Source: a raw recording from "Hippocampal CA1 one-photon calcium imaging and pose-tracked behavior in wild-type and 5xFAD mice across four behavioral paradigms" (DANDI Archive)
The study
A collection of 201 sessions from 47 mice in open fields or a contextual fear task, some given saline or the NMDA-receptor blocker MK-801, for asking how CA1 cells represent place, movement, objects and context across days, genotypes and treatments.

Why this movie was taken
It is one memory-test session of many, not chosen for what it shows. A freely moving wild-type male (F38, 11 months) is back in a chamber explored two weeks earlier, where 7 days ago it got a footshock, then MK-801 (0.3 mg/kg). No shock or injection today. Dorsal CA1 is filmed through a GRIN lens; GCaMP6s brightens as calcium rises in active neurons. Left: fluorescence. Right: local rise above baseline (black 0, white +29.9%), diffuse background subtracted, so field-wide changes show only on the left. The 59.43 s clip (178 frames, each averaging 10 raw frames, about 0.33 s) starts 169 s into the session. Pixels 2.5 µm; rigid motion correction, no bleaching correction. Scored freezing: 1.3-2.3, 3.6-4.9, 33.9-35.0, 46.4-47.8, 49.5-52.0, 52.8-55.7 s. The animal itself is not visible.

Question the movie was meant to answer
Which CA1 cells change calcium, when and where, and does this relate to movement or freezing?

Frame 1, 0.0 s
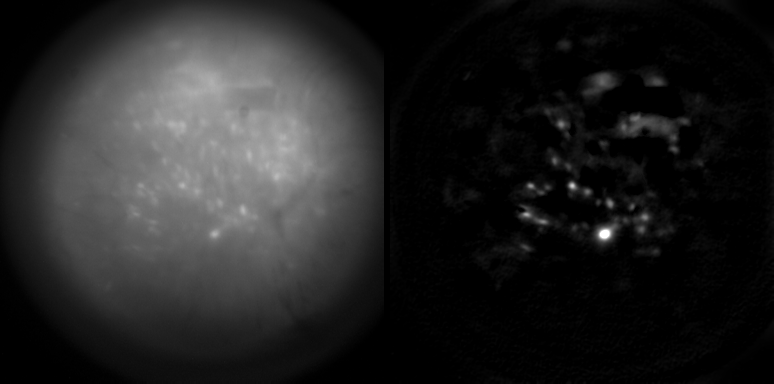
Dorsal CA1 pyramidal neurons are being filmed from above through the lens, probably with some interneurons among them. In CA1 generally, CA3 and entorhinal inputs drive these cells against strong local inhibition, so only a sparse subset fires at once, often tied to place, context or movement. A spike burst opens voltage-gated calcium channels; GCaMP6s then brightens within a few hundred milliseconds and fades over seconds (half-time about 2.5 s in CA1 through a miniscope, PMC7084697), so each frame also carries recent firing. The recording asks which cells become active as this mouse moves or freezes in the chamber where it was shocked a week ago, a memory that post-shock MK-801 may have weakened.

At this moment the mouse is not scored as freezing. One neuron at the lower edge of the cell cluster dominates, its calcium above the top of the display range, consistent with a recent burst. A dozen or more nearby cells are more modestly raised, while many somata visible in raw fluorescence show little rise, so they are probably near baseline. The elongated upper patch borders a straight-edged dark block in raw fluorescence and is probably a recording artefact; the other broad patch lacks cell outlines and probably mixes out-of-focus cells and neuropil. Dark lines crossing the tissue are likely blood vessels. One frame cannot show whether calcium is rising or falling.

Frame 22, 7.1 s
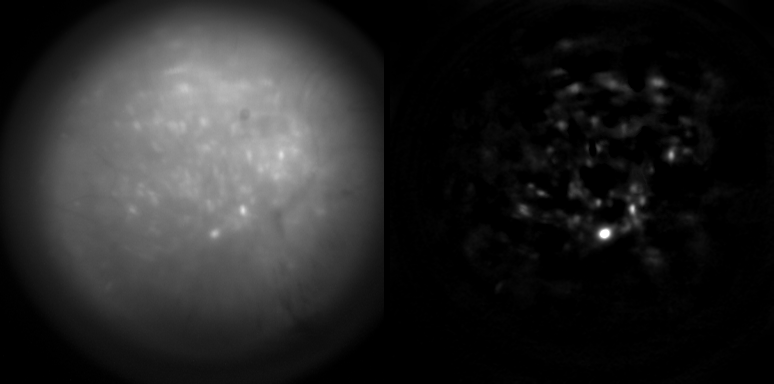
A small group of neighbouring CA1 cells has fired in close succession and is now recovering, while the dominant neuron has fired again. In the group, just beside that neuron, one member peaked by 1.3 s and the brightest by 2.4-2.7 s. Both then faded steadily, and the bright one is at about half its peak by 7.1 s. This fast rise and slow fall fits a burst followed by calcium clearance, with a half-time near 4 s that is somewhat slower than the 2.5 s reported for GCaMP6s in CA1 through a miniscope (PMC7084697). Overlapping out-of-focus light may exaggerate how many cells joined.

The dominant neuron faded from about +46% to +33% by 3.0 s, then jumped to about +53% by 4.4 s, above the display ceiling. One decaying burst cannot explain this, so it spiked again, starting just before the freeze scored from 3.6 s.

The group was already up as the first freeze began and stayed raised between bouts, so it does not simply track immobility. One cell in the cluster began to rise late in the second freeze, at 4.4-4.7 s, and another, on the far side of the field, brightened at 5.4-6.0 s, after it. Single coincidences cannot separate place, movement and fear.

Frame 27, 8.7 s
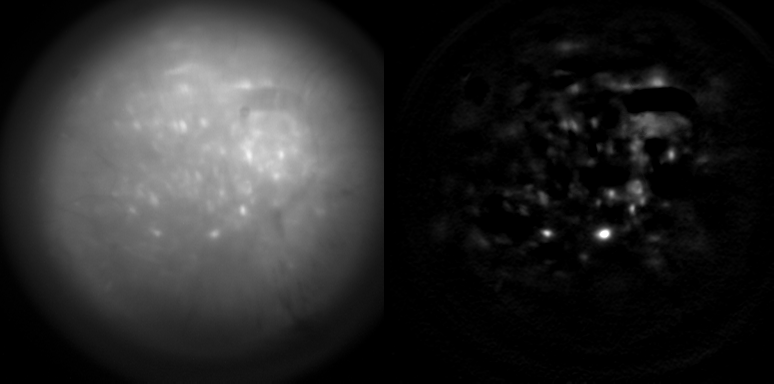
A further CA1 neuron has begun to fire as calcium in the dominant neuron starts to fall. The newcomer, also at the lower edge of the cluster but separated from the dominant cell by several cell widths, was near baseline at 7.7 s, faintly up at 8.1 s and bright by 8.4-8.7 s. It also stands out in raw fluorescence, so the rise is not just a product of background subtraction. An onset of about half a second fits a short spike burst, with calcium entering faster than it is cleared. The dominant neuron still exceeds the display range, but its raw signal has slipped from about +47% to +39% since 7.1 s, as expected if its spiking is tapering. In the earlier group, a broader, rounder source beside the fading bright member rises modestly, so neighbours there are not following one shared time course.

No freezing is scored, and body motion has more than doubled since the second freeze, so movement, place or another cue could drive the new cell.

Raw fluorescence also brightens by about 6% across the cluster from 8.1 s, perhaps from summed cell and neuropil activity. A straight-edged dark block changes position at 8.1-8.4 s, which makes the broad upper patch unreliable.

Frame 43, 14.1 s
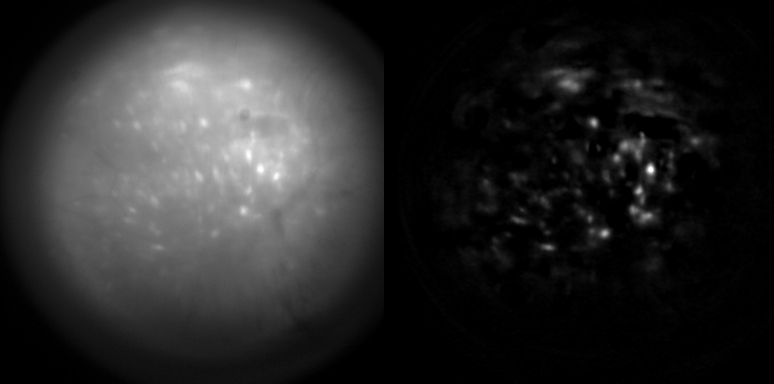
CA1 has recruited a wide wave of cells as calcium drains from the dominant neuron. Between about 8.4 and 10 s, new sources brightened across the cluster, two dozen or so in all, and the field as a whole rose about 9% in raw fluorescence. Body motion was then about two and a half times its level around the second freeze, so the wave fits cells driven as the mouse starts moving or enters new places. Neuropil and slight focus change could add to it, although few cells dimmed at the same moment.

The dominant neuron fell to about +17% by 14.1 s, roughly halving every 5 s. Other cells here fade almost as slowly, so its spiking may largely have stopped by about 7 s. The newcomer lost about half its signal by 10 s, as expected after a brief burst.

The rounder source in the neighbouring group climbed to a peak near 11.4 s and then fell. A cell farther up the cluster was up by 11.4 s and has stayed up. Another, above the group, started at 12.4 s and is bright at 14.1 s, in raw fluorescence too.

All of this falls outside scored freezing. Such turnover would fit place cells during locomotion, but internally driven firing is also possible, and one pass cannot show a repeatable sequence.

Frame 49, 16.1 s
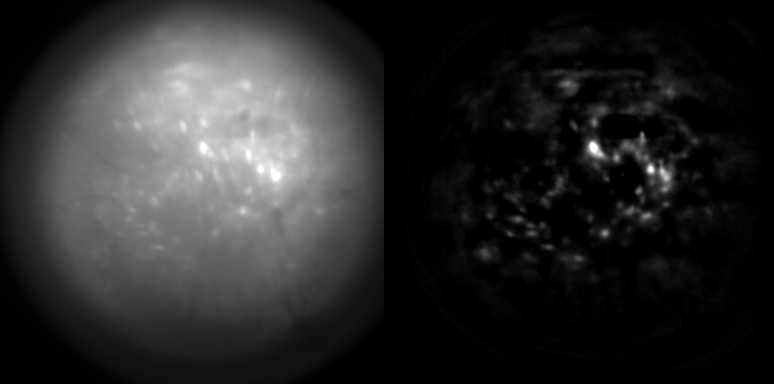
A new CA1 neuron, in the upper middle of the cluster, has become the most active cell. It was near baseline at 14.1 s, faintly up by 14.8 s, and climbed steadily to the brightest point in the field by 16.1 s, clearly in raw fluorescence too. This rise of over a second is slower than the earlier newcomer's half-second onset, so successive spikes or bursts probably added calcium faster than it cleared. That would fit a place cell as the mouse crosses its field, but position is unknown. The dimmer tail beside it could be a neighbouring cell or a dendrite.

Beside the cell that lit up by 14.1 s, which stays bright, a neighbour with high resting fluorescence rose from about 14.8 s to 15.8 s. The cell farther up the cluster meanwhile faded.

With still no freezing scored, the turnover continues outside immobility. The dark gaps around active cells may come from background subtraction, so they are not evidence of inhibition.

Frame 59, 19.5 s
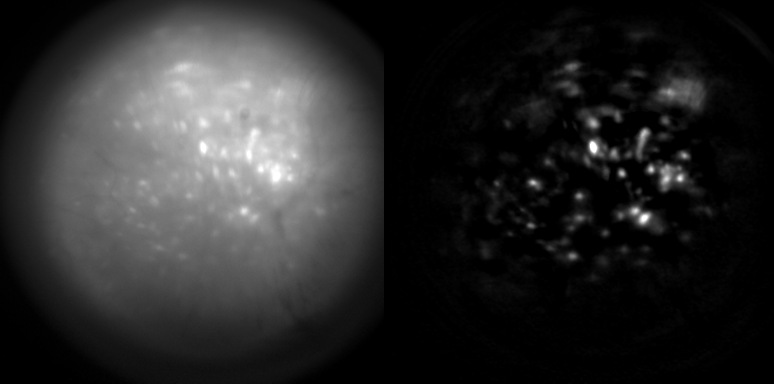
More CA1 neurons are now active together, so this is recruitment onto an already active set rather than a simple handover. The upper-middle neuron has stayed near or above the display maximum since 16.1 s, and its raw signal climbed further until about 18.5 s, so calcium kept entering and the cell is probably still spiking. A lower-edge cell rose from 16.8 s, was bright by 18.5 s and remains so, and an immediate neighbour joined only by 19.5 s. A cell between these two sites jumped at 16.8 s, peaked near 17.5 s and then dimmed, and another across the cluster was up by 17.8 s. These staggered onsets argue against a single focus shift and fit cells receiving different inputs.

A rod-like source above the group strengthened, in raw fluorescence too. It is longer than a typical soma and could be an in-plane dendrite or overlapping cells, but it adjoins the artefactual dark block, which exaggerates its growth.

No freezing is scored and body motion is moderate, so this wider activity may reflect locomotion or exploration, though position is unknown.

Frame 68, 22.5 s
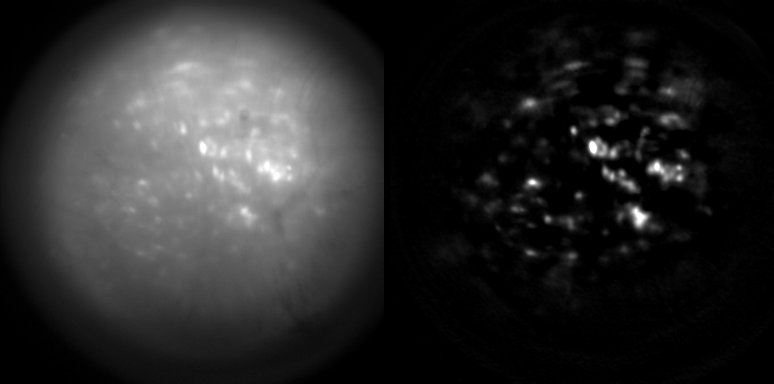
Local sets of CA1 neurons are being recruited while the upper-middle cell keeps filling with calcium, its raw signal creeping up above the display maximum, so it is probably still spiking. At the lower edge, the neighbour that joined at 19.5 s peaked first, near 20.1 s, and then faded. Its partner took a second, larger rise from 19.5 s and peaked near 21 s before fading. They overlap in time, which could come from shared input or from scattered light between touching cells, but their different peaks show two separately driven neurons.

Between these two sites, cells lit up in turn: one just below the upper-middle neuron by 20.1 s, then others in a diagonal row by 21.5-22.2 s, also visible in raw fluorescence. Neighbouring CA1 place cells show no topography of firing positions in two-photon recordings from mice (PMC12933062), so this order need not mean spread from cell to cell. A member of the group across the cluster rose between 20.8 and 21.5 s and has stayed up.

Many sources dimmed together for one frame near 21.8 s and recovered by 22.2 s, so a brief focus shift or blur probably explains the shape changes in the upper sources then. The rod-like source dimmed along most of its length, as one process might, but the artefactual patch faded too. No freezing is scored.

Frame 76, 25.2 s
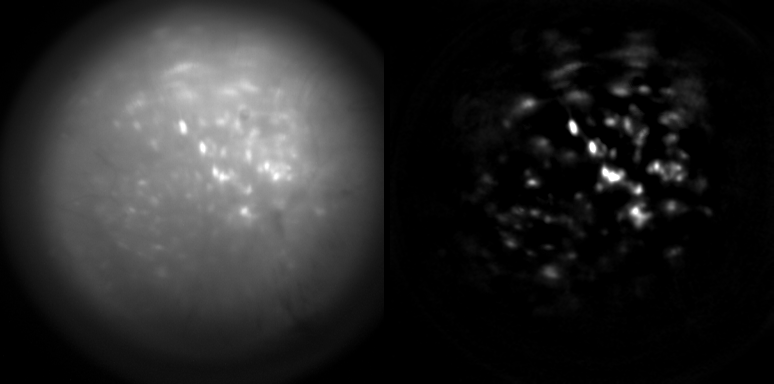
A new CA1 neuron, just above the upper-middle cell, has begun firing strongly. It was modestly raised until 23.5 s, climbed from 23.8 s and was at the display maximum by 24.8 s, clearly in raw fluorescence too. A thin process became visible at its upper end by 24.2 s as the soma brightened, which fits spikes spreading into a neurite and admitting calcium there. Pyramidal dendrites mostly run along this viewing axis, so a process lying in-plane could be a basal dendrite or belong to an interneuron. A faint line also runs toward the upper-middle cell, but it does not show a connection.

The diagonal row strengthened from 23.5 s, its upper members reaching the maximum by 24.8 s, while the lower-edge pair faded until a spot within it rebrightened. The upper-middle cell stays high, but its neighbour dims, so adjacent cells diverge.

The rod-like source appeared to branch at 24.8 s as nearby sources changed together; overlapping cells or tissue movement may explain this. No freezing is scored.

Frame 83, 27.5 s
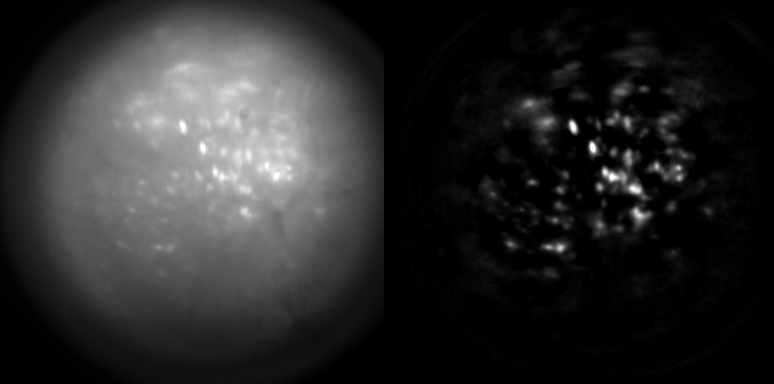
Activity has spread to CA1 cells on the sparser side of the field while the two upper-middle cells and part of the diagonal row wind down. On the sparse side, one cell rose at 25.2-25.5 s and was bright by 25.9 s. Its immediate neighbour followed at about 27.2 s and exceeded it by 27.5 s, with both visible in raw fluorescence. Several small sources between them and the diagonal row also came up from 25.9 s, at different times, which fits separately driven cells better than one abrupt focus change.

The row's upper members faded from about 26 s while a lower one brightened by 27.2-27.5 s, so its cells are not firing as a unit. The two upper-middle cells still look saturated, but their raw signals have turned down, from about +33-34% to +28-29%. That fall is slower than in most cells here, so each probably still fires a little while calcium clearance takes over. The upper one's thin process has faded with it.

The rod-like source broke into faint pieces and nearly vanished, weakening the single-dendrite reading. A broad glow beside the upper-middle cells is probably an out-of-focus cell or neuropil. No freezing is scored.

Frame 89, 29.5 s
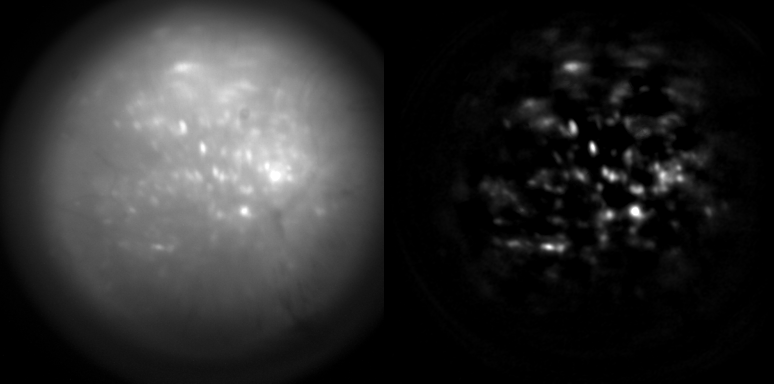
A CA1 neuron at the lower edge of the cluster, at the site of the earlier pair, has fired strongly as the diagonal row winds down. Calcium there was moderate and spread over several overlapping sources until 28.2 s, then one compact soma rose from 28.5 s to the display maximum by 28.9-29.2 s, in raw fluorescence too. This half-second rise fits a fresh burst on top of residual calcium. A smaller source beside it rose from baseline over the same period, probably a separate cell.

The row's lower member dimmed by 28.5 s, while its upper members keep some signal. The higher of the two upper-middle cells has also dimmed by 29.5 s, as calcium clearance outpaces entry. Around the earlier group, a diffuse glow grew from 28.5 s, probably out-of-focus cells or neuropil.

On the sparse side, the first cell of the pair jumped again at 29.5 s while its touching neighbour kept fading, which tissue movement alone would not do, so a new burst is likely. No freezing is scored: body motion is at its highest since the clip began, so this reshuffling accompanies vigorous movement. Movement also makes the sudden upper patch, beside the dark block, doubtful.

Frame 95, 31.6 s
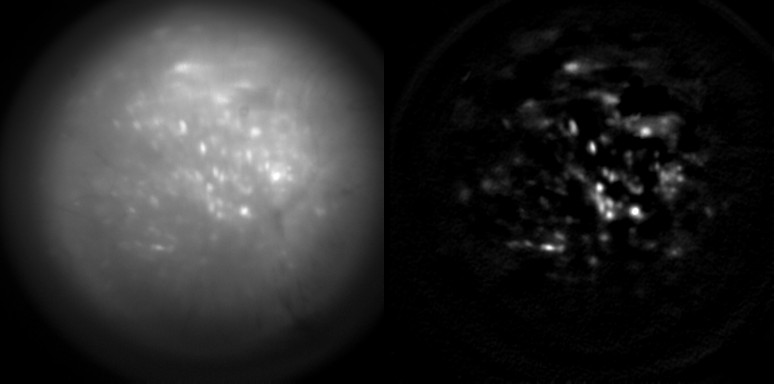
A tight local set of CA1 neurons has been recruited beside the lower-edge cell. That cell's raw signal held near +34-35% until about 31 s and has just begun to fall, so it kept spiking for about two seconds after its burst. The smaller source beside it strengthened by 30.6 s and stayed up, while another just below it peaked near 30.6 s and faded. From 31.2 s, several sources between this site and the diagonal row rose together, forming a curved chain by 31.6 s, visible in raw fluorescence too. This onset within about half a second fits shared input to neighbouring cells, but a neurite or scattered light from one strongly firing cell could contribute. Body motion has dropped sharply from its peak, so the chain came up as the mouse slowed, not as it ran hardest.

Farther up, a compact cell brightened from 30.9 s and stands out in raw fluorescence; the broad patch around it borders the returning artefactual dark block and is unreliable. The higher upper-middle cell keeps fading, consistent with calcium clearance. The sparse-side cell that rose at 29.5 s stays bright while its neighbour fades, which confirms separate firing. No freezing is scored.

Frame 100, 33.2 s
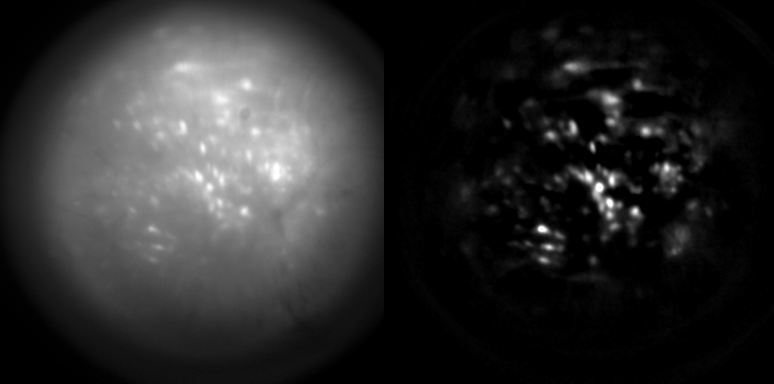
CA1 activity is shifting from the long-active upper-middle neuron to a wider set of cells, still outside scored freezing. That neuron has been losing calcium since about 26 s, hidden at first by display saturation, and is now at about half its peak. The fall is slower than in most cells here, so its spiking probably tapered over several seconds. The compact lower-edge cell also declines gradually, as expected when calcium clearance outpaces entry.

The curved chain instead strengthens: its middle soma passed the display maximum by 31.9 s and reached about +48% by 32.9 s, and elongated sources at its upper end kept rising to 33.2 s, in raw fluorescence too. These separate time courses make scattered light from one cell an incomplete explanation.

On the sparser side, a cell beside the pair appeared at 31.9 s and was bright by 32.6 s, and another followed on the pair's other side. Their similar stretched shapes leave some local focus change possible. The broad glow toward the far edge lacks cell outlines and is probably out-of-focus cells or neuropil.

Body motion is now under a fifth of its peak at 28-30 s, so these cells are recruited while the mouse moves little but is not yet freezing.

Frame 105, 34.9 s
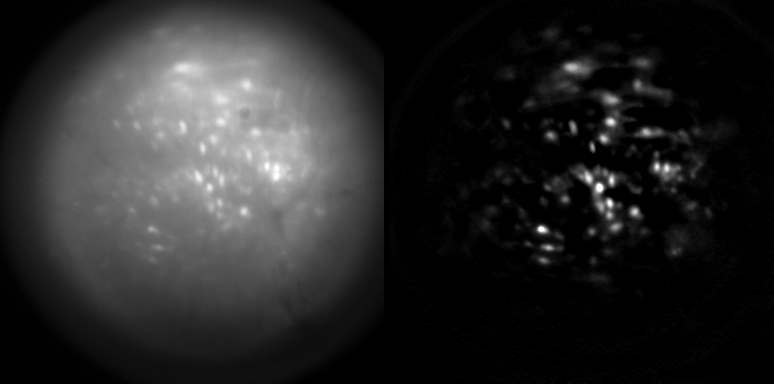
CA1 recruits a new set of neurons during the freeze scored from 33.9 s, on top of an active set carried over from before it. Several scattered cells start to rise within about 0.7 s of each other, from 34.2 s. A compact cell in the upper cluster climbs from about +17% to +27% by 34.9 s. In the earlier group, a second soma doubles its signal by 34.9 s. On the sparse side of the chain, a neuron that was silent at 34.2 s has begun a clear rise by 34.6-34.9 s. Other cells hold steady, so a focus shift does not explain this, and residual calcium cannot, because the cells were flat or fading as the mouse stopped. Shared input during immobility is possible, for instance from a sharp-wave ripple, but ripples are not recorded and one bout is no evidence of a freezing code.

The curved chain's middle soma stays well above the display maximum, with its raw signal still holding near its peak, so it is still spiking, while the chain's elongated upper sources dim modestly. Much of the remaining signal is left from earlier firing.

The broad glow toward the far edge fades, as does an elongated cell in the upper cluster. The rod-like source returned abruptly at 34.2 s just as the dark block reappeared, so it is probably largely artefact rather than a firing dendrite.

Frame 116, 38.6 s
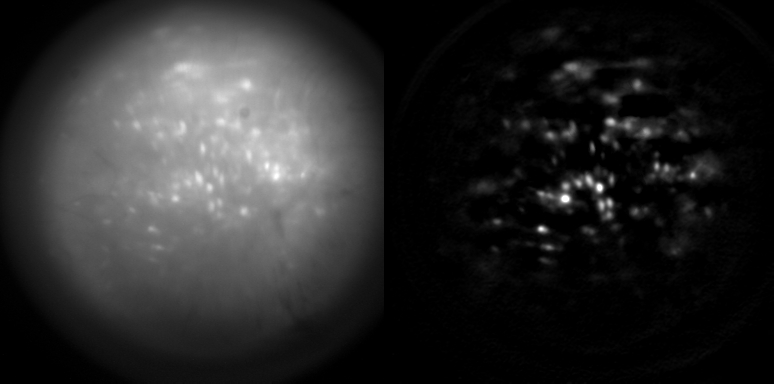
The CA1 neuron that began to rise during the scored freeze has fired very strongly since, and activity has spread among cells between it and the curved chain. Silent at 34.2 s and rising before the bout ended at 35.0 s, the neuron reached about +39% by 36.3 s and a peak near +49% at 37.6-37.9 s, in raw fluorescence too, and has just begun to fall. This climb over three seconds suggests repeated bursts that add calcium faster than it clears. Because the rise started while the mouse was immobile and continued as body motion returned, neither freezing nor resumed movement alone accounts for it.

From 37.3 to 38.6 s several compact sources filled in the gap toward the chain, while the chain's elongated upper sources faded. The chain's middle soma stays bright. Streaks beside the new neuron could be neurites or small out-of-focus cells.

The second soma in the earlier group held its level until about 36.5 s and then faded, supporting a real burst during the freeze. The compact upper-cluster cell peaked just after the bout, and both it and the lower-edge cell now decline, consistent with calcium clearance. The broad upper patch again borders the artefactual dark block.

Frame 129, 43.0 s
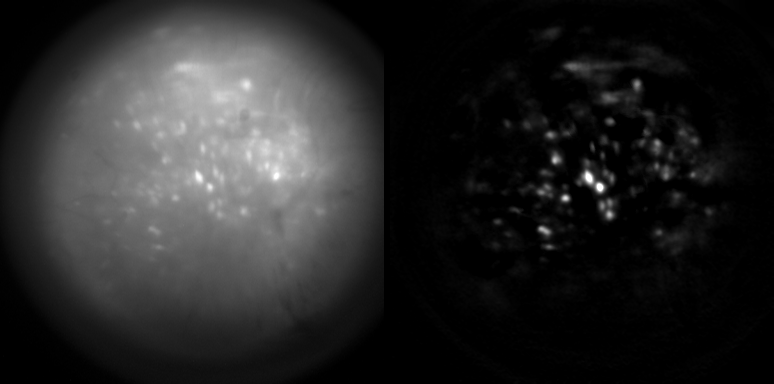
Activity has moved from the cell that fired around the end of the freeze to a CA1 neuron touching the curved chain's middle soma. This neighbour had faded until about 40 s, rose from 40.3 s and climbed steeply from 41.0 s to above the display maximum by 41.6-42.0 s, clearly in raw fluorescence too. The final rise within about a second fits a strong burst. The middle soma fired again at the same time, rising from about +42% to +51% by 42.0 s, so the two touching cells may share an input, though scattered light between them could add to the match.

The post-freeze neuron has lost about half its signal since its peak near 37.8 s. That is close to the fading rate of most cells here, so its firing probably stopped soon after the peak. Most sources that had filled the gap to the chain also faded. A more isolated cell above the chain rose in two steps, at 38.3-39.3 s and by 42.3 s, and a sparse-side cell gained a close partner by 40.6 s, so recruitment is scattered as well as local.

The broad upper patch swelled and vanished alongside the artefactual dark block, so it is not reliable activity. No freezing is scored, and turnover again occurs between bouts.

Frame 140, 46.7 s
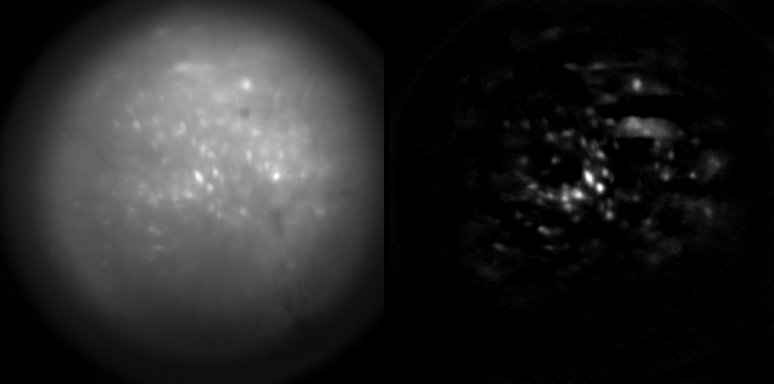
A local set of CA1 neurons has been recruited beside the bright pair at the curved chain, on its sparser side, and the recruitment began before the freeze scored from 46.4 s. One cell there, already moderately active, strengthened slightly by 45.0 s together with small sources next to it. Activity then extended toward the pair: a separate source nearer the pair, silent at 46.0 s, was the brightest of a row by 46.7 s, visible in raw fluorescence too. The staggered order fits separately driven neighbours, perhaps sharing some input, though scattered light and overlapping neurites blur their borders. Body motion is lower than in the preceding seconds, so slowing could contribute, and 0.3 s into a bout most signal still reflects earlier firing.

The pair looks saturated but is losing calcium: its middle soma has dropped from about +45% at 44.7 s to +33%, so its spiking has paused or weakened as the freeze begins. A close neighbour rose at 43.0-43.6 s and had dimmed by 46.7 s, as a single burst would. Diffuse glows around the cluster at 45.0-45.3 s are probably out-of-focus cells or neuropil; the upper patch again accompanies the artefactual dark block.

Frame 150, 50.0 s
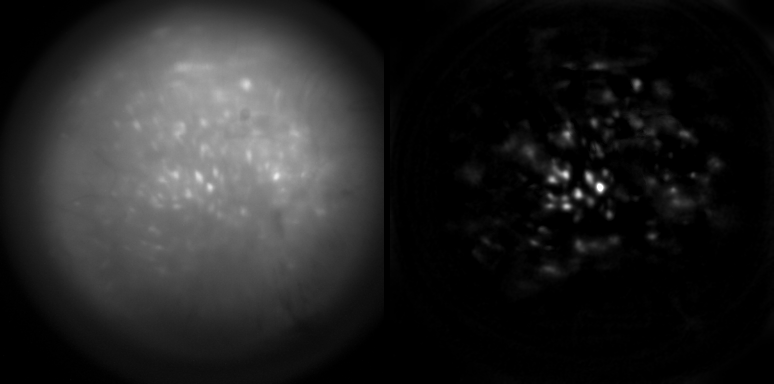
A compact set of CA1 neurons has been recruited around the start of the second of two closely spaced freezes, scored from 49.5 s. Several somata just above the row are bright by 50.0 s, in raw fluorescence too. One began to rise at about 49.4 s, just before the bout was scored, and a neighbour at about 49.7 s, just after. This rapid onset fits near-synchronous bursts, perhaps from shared input. It brackets the freeze onset, so a link to stopping is possible, and the freeze at 33.9 s also brought new cells, though different and more scattered ones. Diffuse glows beside the new cells and elsewhere rise together, so neuropil activity or a slight focus shift may contribute.

During the previous freeze, the row's lower cell climbed from about +11% at 46.7 s to +28% by its end, a rise made during immobility, and it peaked just above the display maximum at 48.0 s. A neighbour farther along followed by 49.0 s. The lower cell has since lost over a third of its signal. In the bright pair, the elongated soma is fading while its partner, which had dipped to about +30% in that freeze, fired again from 49.4 s, so their firing has diverged. The broad upper patch vanished with the dark block, again supporting artefact.

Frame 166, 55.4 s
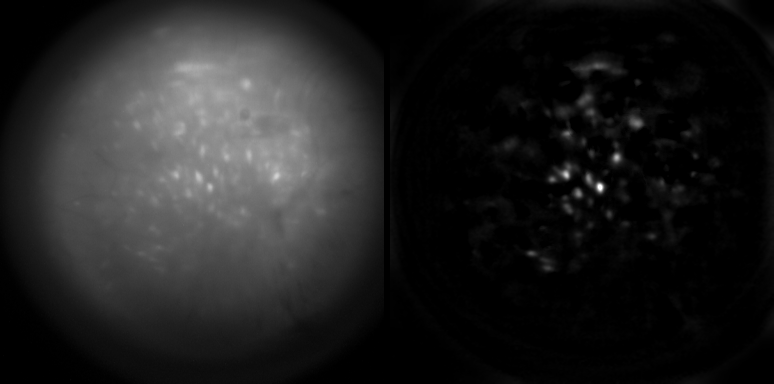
CA1 activity is winding down across the two latest freezes, with one clear recruitment during immobility. A neuron above the bright pair, silent at 50.4 s and faint at 51.0 s, was bright by 51.7 s, in raw fluorescence too. Its onset came about a second into the freeze, so residual calcium from movement cannot explain it. It then dimmed, but rose again slightly at 54.1-54.7 s in the bout scored from 52.8 s, so it spiked again while the mouse was still.

The compact set recruited around freeze onset peaked near 50.4-50.7 s, supporting real bursts, then faded gradually as calcium clearance outpaced entry. The row's cells also dimmed. Very few cells start new rises during the second bout, when body motion is close to zero. In CA1 generally, locomotion-related firing falls during immobility, which could explain this net decline, but natural tapering would look similar.

The pair's compact soma still looks saturated, but its raw signal peaked near +47% at 50.4 s, early in the first of these freezes, and has since drained to about +33%. Its last strong firing therefore came during immobility, and it decays slowly enough that some spiking may continue. The broad upper patch again accompanies the dark block.

